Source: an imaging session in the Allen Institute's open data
# A motor cortex neuron answers each trial's start while noise earns the water

For 41 minutes, the brightness of one neuron in a mouse's motor cortex was wired to a water spout. The mouse succeeded on 91% of trials, grew faster over the first quarter of an hour and faltered near the end. It looks like learning followed by fatigue, but the neuron's own firing had little to do with it. So little light was collected from the cell that random variation in that light moved the spout. Performance rose and fell with the brightness of the whole field of view.

This accident shows what a neuron does when reward scarcely depends on it. It answered the start of each trial, did little for the rest of the spout's approach, and kept that response through 220 rewards. Its neighbours seemed more engaged, brightening as the spout moved and the tongue reached for it, and dimming once water arrived. But half or more of those changes bear the signature of tissue moving under the microscope.

## The circuit and the experiment

Layer 2/3 of primary motor cortex combines sensory and thalamic input with local excitation and inhibition, and passes the result to the deeper neurons that project to the brainstem and spinal cord. A brain-computer interface bypasses that route and makes one chosen cell, the conditioned neuron, the output. In published work with this task, mice raised that cell's activity within tens of trials, and more than that of the cells around it (bioRxiv 2026, PMC12991118).

Here a five-month-old, head-fixed female was imaged about 125 µm below the cortical surface, 19 times a second. She carried the red calcium indicator jRGECO1a, the presumed source of these signals, under the Thy1 promoter, which in cortex labels mainly excitatory neurons. She had also been prepared for labelling noradrenaline neurons, but nothing in these traces identifies their axons. The recording covers the conditioned neuron and 19 hand-picked neighbours. Seventeen of these 20 outlines were roughly the size of cell bodies, and three were fragments 3–4 µm across. Each also collects light from neuropil, the surrounding mesh of axons and dendrites.

A trial began with the spout withdrawing, followed 0.19 s later by a cue. Whenever the conditioned neuron's brightness exceeded a fixed threshold, the spout could advance, in steps of 0.68 mm and with a delay of about 0.3 s. Eleven steps within 10 s, followed by a lick, released water. The next trial waited for the interface to fall quiet for half a second. The mouse earned water on 220 of 243 completed trials. She licked ahead of time on 96% of those, so she was attending to the approaching spout. Her earlier training is not recorded.

Responses below are percentages of each cell's running mean brightness, given with standard errors. A cell counts as responsive when its change exceeds what time-shifted copies of the events produce. Shading and bars in the figures show standard errors.

## 1. Noise supplied most of the drive

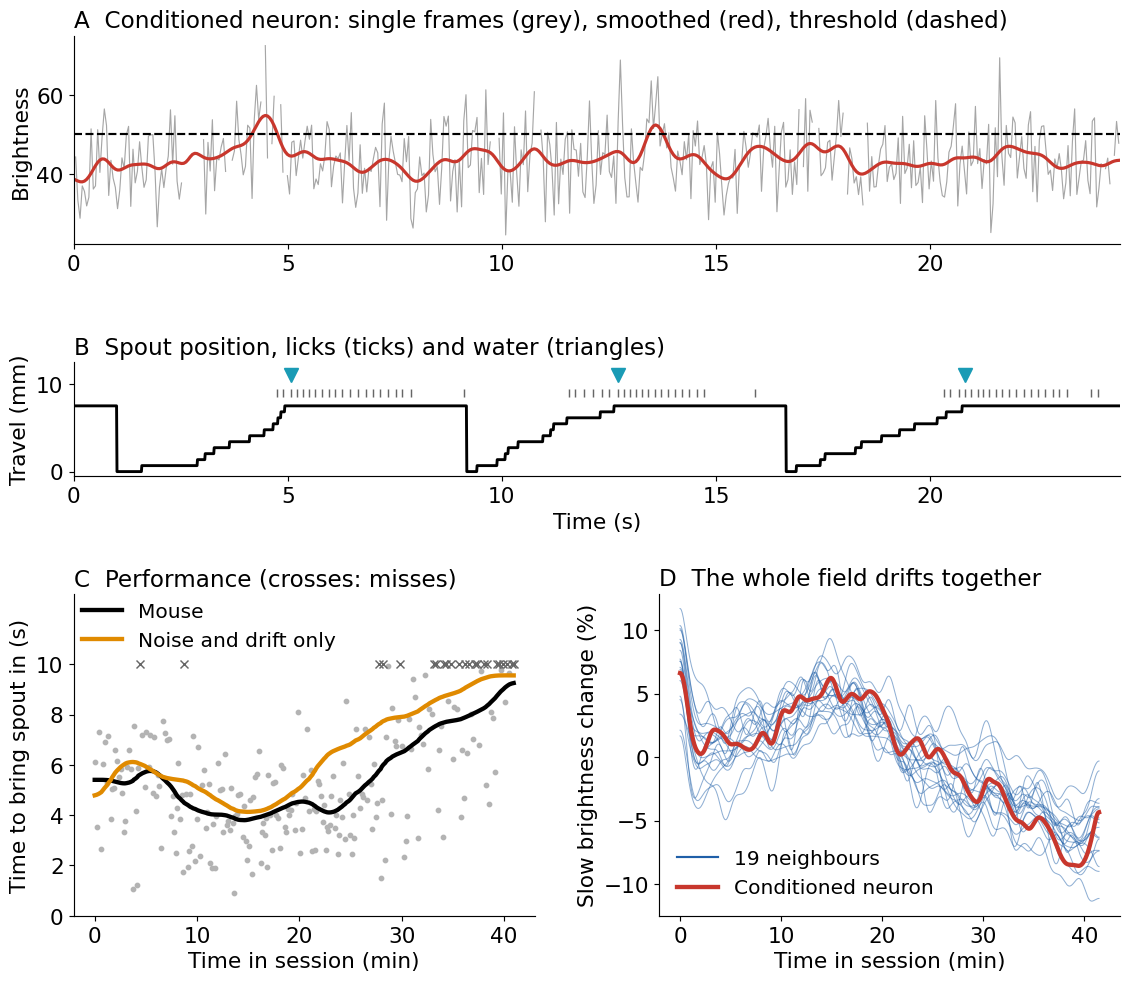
About 87% of the conditioned neuron's fast variance was flicker that did not carry over from one frame to the next. This had the signature of photon noise: across all 20 outlines, it shrank in proportion to the area collecting light. The remaining 13% behaved like calcium, decaying with a time constant near 0.5 s. The threshold lay just one standard deviation of the noise above the cell's mean, and 17% of frames crossed it. In panels A and B, the spout keeps advancing while the smoothed signal stays below threshold.

A simple model of the interface, fed the real signal, predicted individual trial durations well (rank correlation 0.85) and succeeded on 84% of trials. A simulated cell with the same mean brightness, noise and slow drift, but no calcium events, succeeded on 83%. That mean includes the real cell's activity. Dimming the simulated cell by about 2%, to the real neuron's level between trials, gave 69%, and dimming it by 5% gave 45%. Conversely, smoothing the real signal over about a quarter of a second, which removes much of the flicker, cut success to 11%.

The neuron did contribute, supplying roughly a third of the drive if its between-trial level is taken as rest. Its real signal brought the spout home in a median of 5.2 s in the model, against 6.1 s for the eventless cell of equal brightness. But the mouse could collect most of her water without modulating it at all.

The whole field was dim, and this cell was the brightest of the 20. One possible cause is the excitation wavelength, listed as 920 nm. These indicator mice were characterised in cortex at 1,100 nm (PLoS One 2018, PMC6181368).

## 2. The apparent learning belonged to the whole field

The median approach took 5.8 s in the first 40 trials and 4.0 s in the next 80. It took 8.5 s in the last 43, of which only 25 succeeded. Over the same periods, after a sharp drop in the first two minutes, the neighbours brightened by 2% and then dimmed by 8% (panels C and D above). The conditioned neuron followed their slow course almost exactly, with a correlation of 0.98. While performance improved, its brightness relative to theirs changed by less than 0.5%.

When a threshold sits within the noise, a small rise in baseline produces many more crossings. Across ten-trial blocks, field brightness and approach time correlated at −0.88. With the shared drift removed from the real signal, the modelled approach stayed between 4.8 and 5.9 s throughout, and the late collapse disappeared. The fit is not perfect. In trials 121–160 the mouse took 4.1 s where noise and drift predicted 6.0 s, which leaves room for a real neural contribution.

The cause of the drift is unknown. It did not track focal depth, which stayed within about 3 µm, but it did partly track a slow sideways shift of the tissue (correlation −0.6). Bleaching could explain the decline but not the earlier rise. Changes in the optics, blood volume or arousal could all contribute, and blood vessels alone can produce sizeable signals in two-photon imaging (eLife 2025, PMC12119086). Whatever its source, the change was not the selective strengthening of one neuron that this task is designed to produce.

## 3. The conditioned neuron answers the trial start within half a second

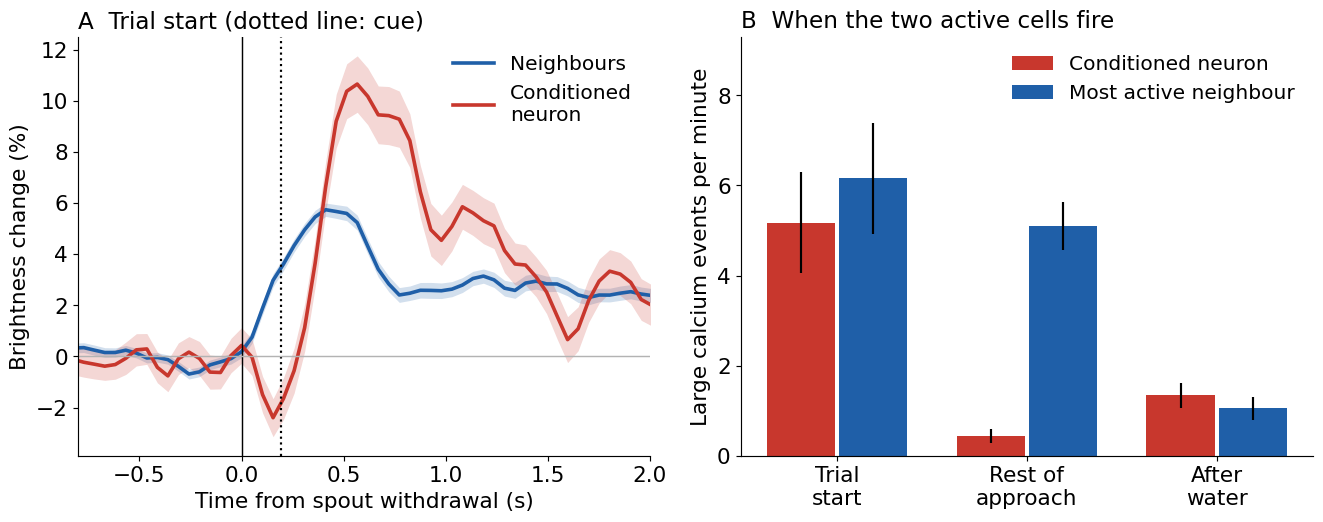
The start of a trial raised brightness in 15 of the 19 neighbours and lowered it in none. Together they rose by 4.8 ± 0.2%. They reached half their peak 0.15 s after the spout began to withdraw, so the rise was under way before the cue. Over half of it is probably movement of the tissue, as section 5 explains.

The conditioned neuron dipped briefly, as that movement predicts, and then rose, reaching half its peak at 0.40 s (95% interval 0.37–0.43 s). Between 0.45 and 0.9 s it stood 9.8 ± 0.9% above its pre-trial level, the largest response of any cell in that window. Allowing for movement left this rise undiminished. By 2 s most of it had gone. The response saved about 0.3 s of approach time on average, compared with starting the modelled trials at arbitrary moments.

The cell might respond to the cue itself, to the withdrawal, or to a movement the mouse makes afterwards. The fixed interval between withdrawal and cue prevents a choice among these. Neither the neighbours' early rise nor their pre-trial level predicted its response on single trials, although noise would hide a weak link.

Reward did not enlarge the response. It measured 11.9 ± 2.1% in the first 40 trials, 13.0 ± 2.5% in the next 40 and 8.8 ± 1.8% in the last 43, with no significant trend. It was probably in place before the session began.

## 4. Its large events are rare and cluster at the trial start

Only two cells produced frequent events that stood well clear of the noise. The conditioned neuron had 54, or 1.3 per minute, and the most active neighbour had 141, or 3.4 per minute. Shuffled frames yielded only one or two false events in each. The events had median heights of 27% and 23% and were about half a second wide. Every other cell had 12 events or fewer, but smaller events would be invisible here, so those cells need not have been silent.

The two active cells divided the trial differently (panel B above). In a one-second window after the start, both produced five or six events per minute. For the rest of the approach the neighbour kept going at 5.1 per minute, while the conditioned neuron fell more than tenfold, to 0.4. It recovered to 1.3 per minute after water, when its activity could no longer earn anything.

The conditioned neuron's events showed no sign of tissue movement and probably reflect bursts of spikes. The neighbour's are less certain. Its outline was the most sensitive to movement, and its events tended to coincide with movement elsewhere in the field, although this accounted for only a fifth of their height.

About half of the conditioned neuron's events fell within approaches, which filled about half the session. Only 28 of the 220 successful approaches contained one. On average the cell was no brighter while it controlled the spout than at other times. A plausible reading is that its existing inputs set its timing, and that rewards delivered largely by noise gave the circuit little reason to change it.

## 5. The neighbours that respond most are those that shake most

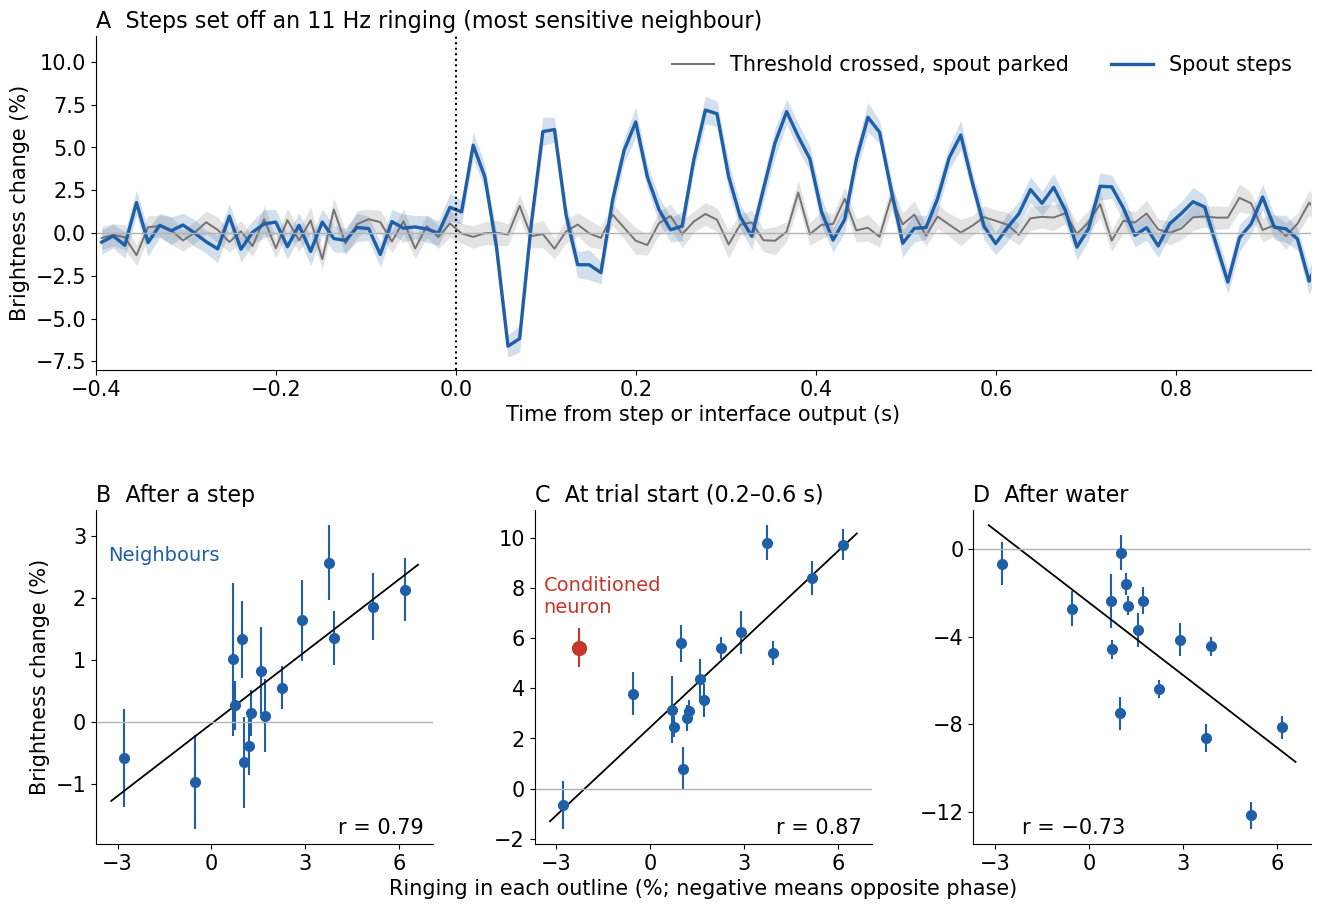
The neighbours appeared to follow the spout. After 412 steps that ended a pause, well away from the trial start and from any tongue contact, they rose by 0.8 ± 0.2%, peaking about 0.35 s later. They did not rise with the conditioned neuron beforehand, or after threshold crossings made while the spout was parked. This looks like a sensory response.

But steps also made the signals ring. Because steps fall at random times between frames, their average resolves changes faster than the frame rate. It shows an 11 Hz oscillation that began within a few hundredths of a second and faded over about a second (panel A). The ringing appeared in 15 of the 20 outlines and reached ±6% in one. It followed the spout's withdrawal too, and vanished when the spout was parked. It is too prompt and too fast for calcium, and is almost certainly vibration from the spout's motor.

The ringing measures how much each outline's brightness changes when the tissue moves, and that sensitivity predicted the slower responses. Across the 16 cell-sized neighbours it correlated at 0.79 with the step response, 0.87 with the trial-start response, 0.83 with the response to first tongue contact and −0.73 with the change after water (panels B–D show three of these). Two outlines clearly rang in opposite phase to the rest, and both dimmed just after the withdrawal while the others brightened. One was the conditioned neuron, whose later rise stands well above the line in panel C.

Removing this movement pattern left nothing of the step response (−0.1 ± 0.2%) and 2.2 ± 0.3% of the trial-start response. The likeliest explanation is that the mouse flinches or braces when the spout moves, displacing the tissue in the same direction as the vibration does. That displacement is inferred. The microscope's motion record, an average logged once a second, shows only about 0.2 µm at the trial start.

## 6. The field brightens with reaching and dims with drinking, partly through movement

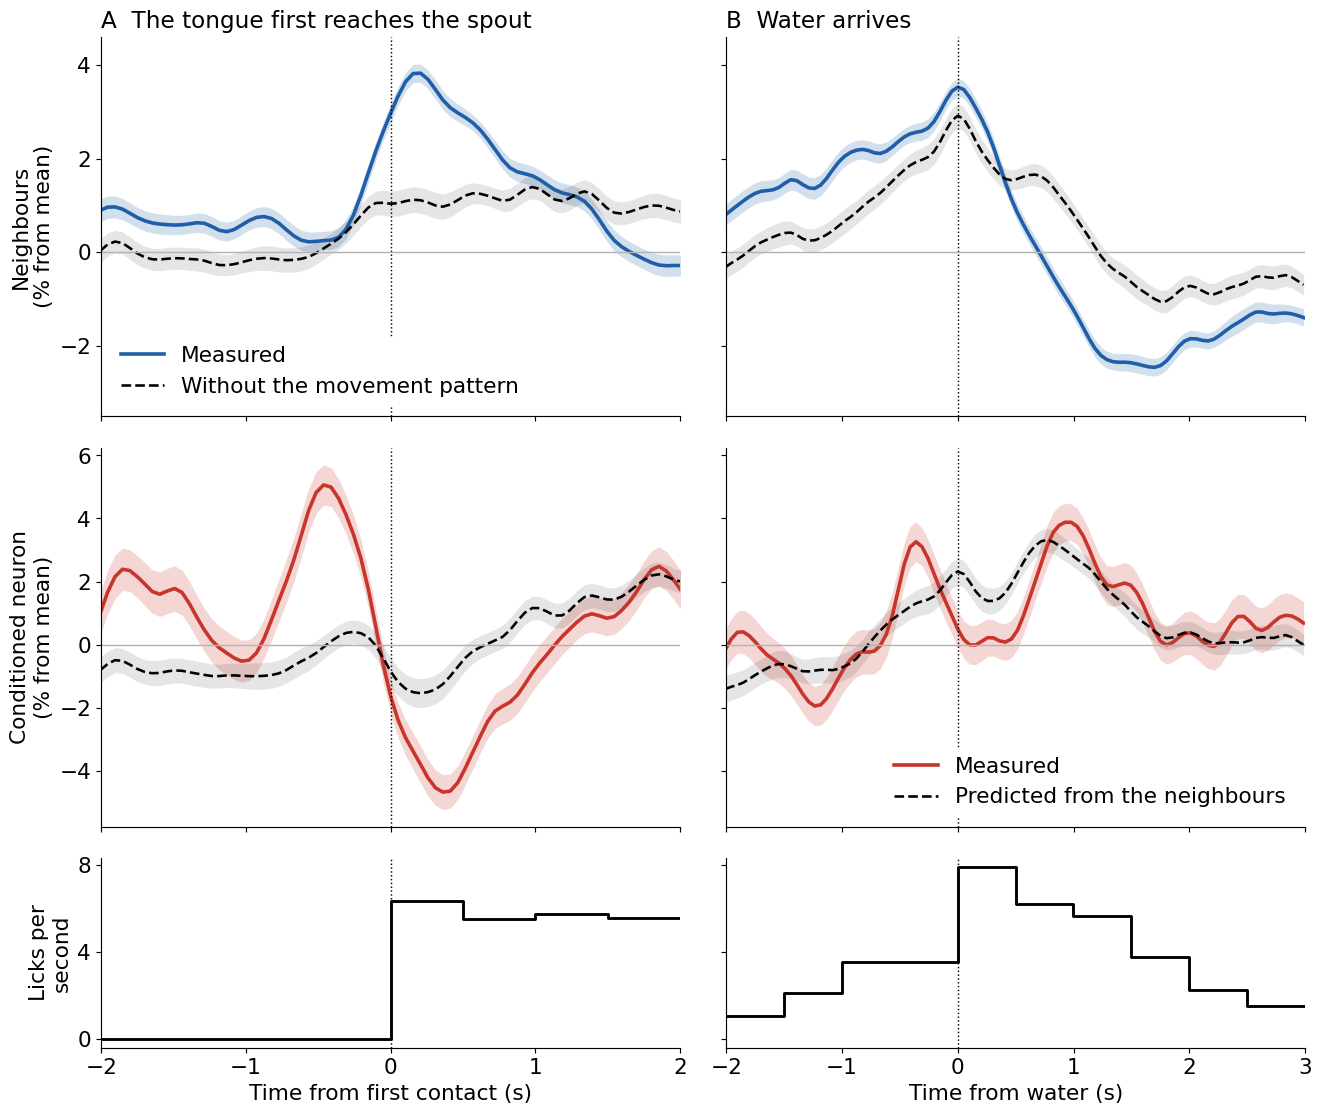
The tongue usually first touched the spout after the ninth step, a median of 1.1 s before water. Fourteen of the 19 neighbours brightened around this contact. Their shared rise of 2.8 ± 0.2% was half complete 0.12 s before the touch, when the tongue was presumably already moving. It was just as large in the 21 trials with no step in the preceding 0.4 s.

Reaching also explains an apparent ramp towards reward. The neighbours sat near 0.8% above their mean for most of the approach and climbed to 3.0% over the last two positions. Spout position predicted 11% of the variance in their smoothed signal, but licking alone did as well, and before the tongue made contact position predicted none. They showed no sign of tracking distance.

After water, 15 neighbours dimmed and none brightened. The population fell by 4.7 ± 0.2%, passing halfway at 0.56 s and settling at its between-trial level. Licking rate cannot explain the fall. During steady licking before water, at 5.6 licks per second, the neighbours stood 2.8% above their mean. During steady licking one to two seconds after water, at 5.9 per second, they stood 2.0% below it.

Movement probably explains much of it. The brain shifted about 1 µm between reaching and drinking, and two-thirds of the gap between the two kinds of licking followed the movement pattern. Without that pattern, the neighbours rose by 1.1 ± 0.3% at contact and fell by 2.6 ± 0.3% after water (dashed lines, top row). Discounting the logged shift as well leaves 0.6% and 1.5%, although this may overcorrect, since real activity accompanies the movements that displace the brain. My guess is that the mouse strains towards the spout and relaxes once she is drinking.

The conditioned neuron did roughly the opposite, as its reversed sensitivity to movement predicts. Its peaks just before contact and water in the figure are built into the task, because they caused the steps. About a second after water it rose 3.2 ± 0.5% above its mean, and the neighbours' signals predicted a rise of 2.8% (dashed line, middle row). After first contact it sank 3.8 ± 0.4% below its mean. Allowing for the same prediction leaves it at about its between-trial level, so the dip needs no inhibition to explain it.

## 7. One stable pattern dominates the neighbourhood

The responses persisted while performance rose and collapsed. Across the 17 cell-sized outlines, response sizes in the two halves of the session correlated at 0.88 for trial start, 0.90 for first contact and 0.87 for water. The conditioned neuron's whole response profile agreed as well between halves as between alternate trials (0.75 in both cases).

The neighbours were also much alike. A single time course accounted for 86% of the repeatable trial-related variation among the 16 larger ones. How strongly each expressed it correlated at 0.83 with its ringing. Their stability may therefore reflect how each outline sits on the tissue more than any lasting preference of the cell inside it.

The shared signal that remains, about 2% at the trial start and around water, could well be neural. Sensory input is known to shape the membrane potential of motor cortex neurons (PLoS Biology 2026, PMC13089743), and movement-related activity is widespread in the brain (Nature Neuroscience 2025, PMC12779545). But neuropil light entering every outline would look the same as common input to the cells, so the counts of responsive neighbours do not show how many cell bodies fire. The conditioned neuron's late response and discrete events are the strongest evidence here for activity belonging to a single cell.

## What the session adds

In this one mouse, a neuron in superficial motor cortex brightened about 0.4 s into the trial and then fell largely quiet while reward arrived mostly by chance. The tissue around it seemed to follow the spout, the reach and the drink, but much of that was probably movement. High success, improving speed and reliable task-locked signals all appeared without skilled control of the interface, so such patterns alone are weak evidence of control.

The session does not contradict the rapid learning reported with this task elsewhere. It suggests, without testing it, a condition for that learning: a neuron's firing has to make a clear difference to the outcome. Here it made only a modest one, and after 220 rewards the conditioned neuron still responded much as it had at the start.

